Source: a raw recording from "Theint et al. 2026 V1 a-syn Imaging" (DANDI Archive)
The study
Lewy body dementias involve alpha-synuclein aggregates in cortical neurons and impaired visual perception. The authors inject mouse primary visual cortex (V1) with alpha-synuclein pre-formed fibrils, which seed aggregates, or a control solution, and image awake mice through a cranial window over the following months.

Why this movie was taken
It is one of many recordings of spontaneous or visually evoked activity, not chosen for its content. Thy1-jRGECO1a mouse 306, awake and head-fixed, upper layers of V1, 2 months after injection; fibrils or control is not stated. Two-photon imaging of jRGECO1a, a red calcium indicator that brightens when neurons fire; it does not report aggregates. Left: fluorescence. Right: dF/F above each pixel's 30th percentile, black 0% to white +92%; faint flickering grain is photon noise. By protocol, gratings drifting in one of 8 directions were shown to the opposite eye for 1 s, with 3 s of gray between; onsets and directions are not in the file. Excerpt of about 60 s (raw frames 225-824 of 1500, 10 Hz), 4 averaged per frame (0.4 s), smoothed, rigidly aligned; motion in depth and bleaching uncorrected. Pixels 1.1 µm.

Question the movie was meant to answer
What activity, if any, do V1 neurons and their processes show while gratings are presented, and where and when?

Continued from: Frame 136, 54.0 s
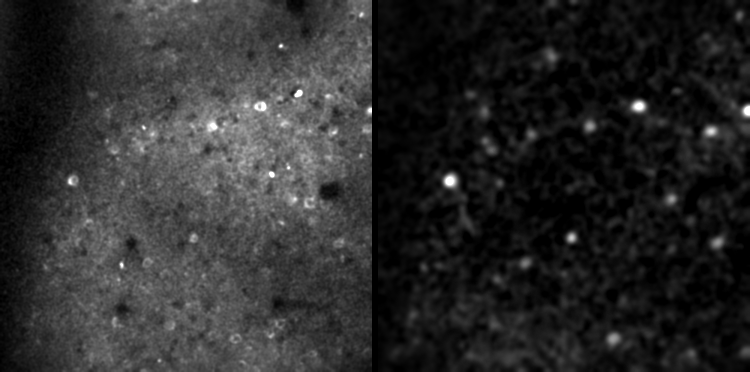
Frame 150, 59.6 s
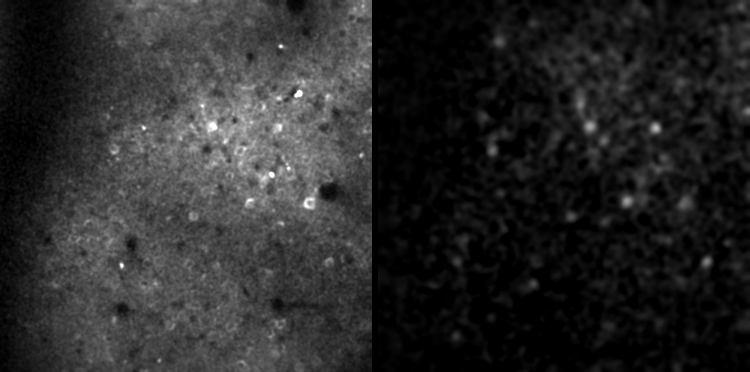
V1 ends the 54.0 s bout quickly, fires a few isolated bursts, has one more somatic bout, then returns to weak shared activation. By 54.8 s the flank soma and the upper-field leaders have lost their strong signal, leaving a few modest cells, mostly toward the flank and in the lower field. One central soma and one lower-field soma burst at 55.2 s, another lower-field soma brightens at 56.0 s, and an upper-edge cell fires at 56.4-56.8 s. At 57.2-57.6 s a lower-field soma becomes brilliant while the upper-corner cell, one below the large vessel and the lower-field soma of 56.0 s fire with it. Most of this signal is gone by 58.8 s.

At 59.6 s neuropil rises mainly in the upper and central field, with modest somatic signals, and the vessel-side soma weakens after being bright at 58.8 s. Dark structures are unchanged, so the returning rings are probably active cells.

The 57.2 s onset follows 53.2 s by 4.0 s, and its leaders are those of 25.2-26.0 s, 32 s earlier, which supports grating drive. The closing neuropil rise falls in the gap and could be spontaneous or arousal-related.

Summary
Pyramidal neurons in upper V1 receive input through the neuropil. Those driven past threshold spike, admit calcium and brighten jRGECO1a, which fades within a few tenths of a second after firing stops. Over this minute V1 works in brief somatic bouts that start every 4.0 s, at 1.2, 5.2, 9.2 s and so on to 57.2 s, each lasting about a second; those at 17.2 and 49.2 s are weak. Different small groups fire in successive bouts, but the groups return: in six of the seven pairs of bouts 32 s apart (for example 13.6 and 45.6 s), four to six of the most active cells are the same, where chance predicts one or fewer.

Neuropil takes part in the bouts, most strongly at 1.2 and 53.2 s (about 12-13%), and its lower-field share rises at each bout. It also rises with few strong somata between bouts, at 11.6-12.0, 15.2, 31.6-32.4, 40.0, 44.8 and 59.6 s. Field-wide falls at 10.4, 22.8-23.2, 38.8-39.2 and 48.8 s leave vessels and other dark structures unchanged, so they are probably real lulls rather than large depth shifts, although a small one cannot be excluded.

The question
The movie answers most of it. Activity occurs in scattered somata across the field and in broad neuropil; the shadowed edge is uninformative. In time, somatic firing is locked to a 4 s rhythm, matching the grating cycle. In this excerpt 4 s is the strongest period in somatic activity, as in another grating recording of this mouse, while its black-screen recording lacks that peak. Gratings therefore very probably drive these bouts, within about a frame of onset, even though onset times are missing.

The ensembles also carry stimulus identity. Bout patterns are most alike 32 s apart (mean correlation 0.59), the time needed for eight directions, moderately alike at 16 s (0.26), and opposed at 8 and 24 s (about -0.37). A fixed sequence in 45-degree steps would produce this if cells are tuned to orientation and partly to direction. The sequence is inferred from the activity, so preferred directions cannot be named, and two repeats do not give tuning curves. Any effect of treatment cannot be judged.

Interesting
1. The soma beside the large vessel does the opposite of its neighbours: it is bright in gaps (12.0, 24.8, 32.0, 44.4 s) and dimmer during all 15 bouts than just before them. It is probably suppressed by the gratings through local inhibition, or active during gray. I am confident of the pattern, not of the cause. Recording inhibitory neurons, or varying contrast, would test this.

2. Neuropil-dominated rises mostly fall 2-3.6 s after bout onset, later than an offset response to a 1 s grating should appear. Arousal, running or spontaneous input are better candidates, with low to moderate confidence. Lower-field neuropil leads at bout onset, perhaps reflecting retinotopic input. Recording running, pupil size and stimulus position would separate these.

3. Neighbouring somata have separate, reproducible drive: in the cluster by the vessel branch one cell dominates at 1.6 and 33.6 s and the other at 5.6 and 37.6 s. This fits the mixed ("salt and pepper") layout of orientation preference described in mouse V1 [PMC5519560]. More repeats with known directions would confirm it.

4. Compact, very bright spots persist from 0.0 to 59.6 s with little dF/F. Lysosomal indicator, reported in Thy1-jRGECO1a mice [PMC6181368], is the likeliest identity, though lipofuscin is possible. They say nothing about synuclein aggregates. Spectral imaging and post hoc lysosome staining could settle this.

